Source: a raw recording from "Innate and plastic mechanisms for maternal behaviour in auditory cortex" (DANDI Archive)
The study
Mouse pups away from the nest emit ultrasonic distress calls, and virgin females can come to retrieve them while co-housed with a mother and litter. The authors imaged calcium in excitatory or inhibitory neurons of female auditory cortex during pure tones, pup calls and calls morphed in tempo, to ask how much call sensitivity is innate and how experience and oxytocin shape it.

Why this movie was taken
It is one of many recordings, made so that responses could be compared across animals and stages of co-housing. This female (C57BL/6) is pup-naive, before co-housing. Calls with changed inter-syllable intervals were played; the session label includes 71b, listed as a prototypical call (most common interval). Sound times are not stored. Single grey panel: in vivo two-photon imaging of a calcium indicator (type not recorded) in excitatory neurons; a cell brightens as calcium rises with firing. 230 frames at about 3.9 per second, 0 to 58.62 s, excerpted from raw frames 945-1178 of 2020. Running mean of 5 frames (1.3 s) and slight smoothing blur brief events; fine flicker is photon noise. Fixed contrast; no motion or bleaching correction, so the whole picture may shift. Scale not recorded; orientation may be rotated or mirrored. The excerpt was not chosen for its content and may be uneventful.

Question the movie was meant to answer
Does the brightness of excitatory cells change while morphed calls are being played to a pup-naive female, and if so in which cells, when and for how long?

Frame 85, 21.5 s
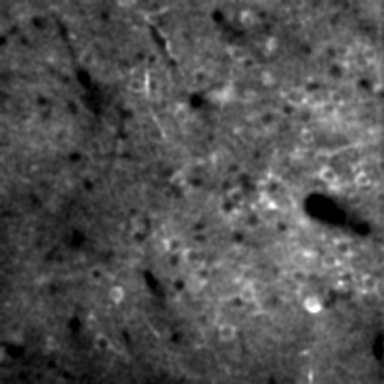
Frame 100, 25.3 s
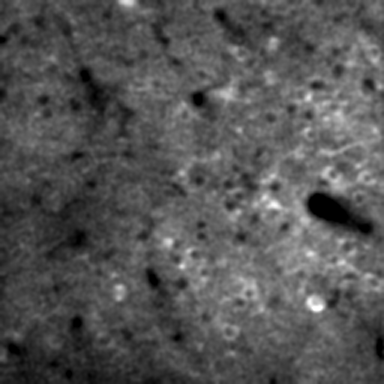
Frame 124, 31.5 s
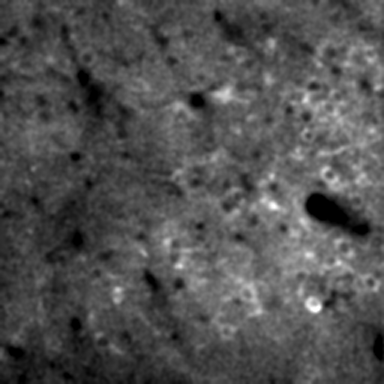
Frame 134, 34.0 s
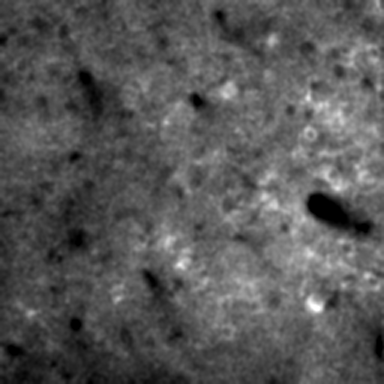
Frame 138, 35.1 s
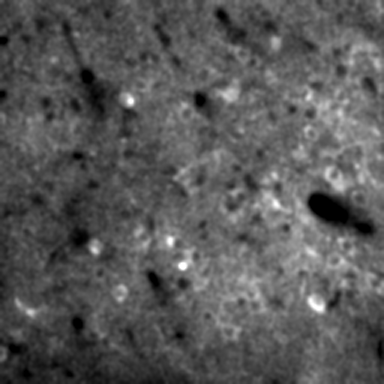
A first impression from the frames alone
Neurites reach full calcium signal before the soma they seem to belong to, in two events. Seen: at 21.5 to 22.3 s the thin processes are already bright while the edge soma is barely visible. The soma peaks near 24 s, when the processes are almost gone. From 39.7 to 41.0 s the processes again level off early while the soma keeps brightening. Near 43 s the processes return without a clear rise in the soma, which is already bright. Known: back-propagating spikes fill thin dendrites quickly and somatic indicator rises more slowly, but dendritic spikes or plateaus can also begin without, or before, strong somatic firing. Inference: the lead could be volume and kinetics, or dendrite-led events. Two neighbouring cells remain possible, and the soma is cut off by the image edge.

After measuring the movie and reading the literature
Thin branches fade faster than the cell body
In a nerve cell of the mouse auditory cortex, cut by the picture edge, the thin branches and the cell body light up within about a quarter of a second of each other, but the branches fade quickly while the cell body keeps its signal, which is ordinary behaviour and does not show that the branches fire first.

The test that could show branches firing before the soma, faster unaveraged imaging with a depth stack, cannot be run here. At 3.9 frames per second, 3 of 4 measurable onsets of this cell start in the same raw frame in soma and branches; in the fourth, three branches are one frame early while the fork and left branch wait with the soma. I therefore do not keep the claim of a branch lead.

What is seen is a neuron cut by the upper edge whose branches brighten with it and fade sooner. In the averaged movie the branches reach half height 0.22 to 0.29 s before the soma in both events. Averaging smears onsets, and cropping and clipping distort the somatic peak, so I undid the running mean. The late somatic peak near 24 s then proves to be a second burst, present in the branches too, added to a signal that had not decayed. The statement that the soma does not rise near 43 s is wrong (834 to 1139).

The same cell appears in rec_15980849. Over both movies, 12 of 12 large branch peaks carry a somatic step above quiet-frame level, and in 12 of 12 the branches lose a larger fraction of their signal than the soma. A leaky integrator acting on the branch trace gives R2 0.92 and 0.93 at zero lag, and the best lag puts the soma slightly ahead, not behind. The fitted decay differs twofold between movies, so this describes the cell rather than measuring a constant.

Five other cells with visible processes, in two movies of this mouse, give a mixed check. Branch signals fade faster in 5 of 5, but reach half-rise first in only 1 of 5; in the rest the soma is level or earlier, with clipping partly to blame. Faster fading is thus the repeatable part; earlier rising is not. All six cells come from one animal.

Cause is untested. Surface-to-volume ratio and buffering are the usual explanation. Ownership of the branches by the edge soma is inferred from the visible fork. Focus disturbance precedes event 2 and may colour its onset; row-by-row scan timing shows no consistent trend.

The nearest paper I opened, PMC6974354, already reports slower rise and decay in soma than dendrites with shared events, and a review gives the volume argument (PMC6664352). Nothing is left as new beyond another example. The source paper could not be opened. I score this as ordinary: a caution about reading firing order from averaged frames.

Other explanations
1. Dendrite-led events (spike or plateau before somatic firing), about 6%. For: 1 of 4 undone onsets has three branches one frame early; only 1 of 5 other cells shows the early half-rise, so kinetics alone are not a complete account. Against: 3 of 4 onsets in the same raw frame; fit lag has the opposite sign. Needed tests, not possible here: imaging well above 3.9 Hz, or electrical recording.
2. Two neighbouring cells, about 6%. For: soma cut off, no depth stack, lag differs between branches. Against: somatic step in 12 of 12 large neurite peaks and continuity at the fork.
3. Focus or movement bringing processes into view, about 2% as the sole cause. For: focus correlation 0.88 at frames 87-89, larger disturbance at 141-155 just before event 2. Against: event-1 difference image shows essentially only this cell, and the events recur. It may distort the onset of event 2.
4. Averaging, clipping and edge cropping, about 6% as the sole cause of the apparent lead: they affect somatic peak time and size, but faster fading survives undoing the average.
5. Raster timing within a frame: first-frame share by picture row has no consistent trend (event 1 0.17-0.25; event 2 0.12-0.13 at the top v 0.18-0.24 below; rec_15980849 0.22-0.36), so not supported in general.

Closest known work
PMC6974354 (opened, passages read), nearest: GCaMP6s in soma, trunk and tuft of layer 5 cells of awake mouse visual cortex; says rise and decay are slower in soma than dendrites, compartments highly coupled, 1.4% of tuft events without a somatic event. Same: shared events, slower soma. Differs: visual cortex, apical dendrites, known identity, many cells. Left as new here: nothing beyond another example in auditory cortex.
PMC6664352 (review, opened, passages read): rapid dendritic rise, longer somatic decay expected from larger volume. Same mechanism, no such recording.
PMC6821494 (opened, passages read): most dendritic transients coincide with global events; decay differs between soma and dendrite. Motor cortex, task, 15 Hz.
PMC9233502 (not opened, search text only): tuft and basal dendrites in auditory cortex; learning, not timing.

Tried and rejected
Branch lead by cross-lag fit: opposite sign. Raster scan as cause: no consistent row trend. Focus or drift as sole cause. Branch-only event in rec_15980849 at 107-109: a small soma step is present. A general rule that branches reach half-rise first: failed in 4 of 5 other cells. Link to calls: no sound times. Not possible here: unaveraged raw frames, faster imaging, depth stack. Three other-animal movies not opened.

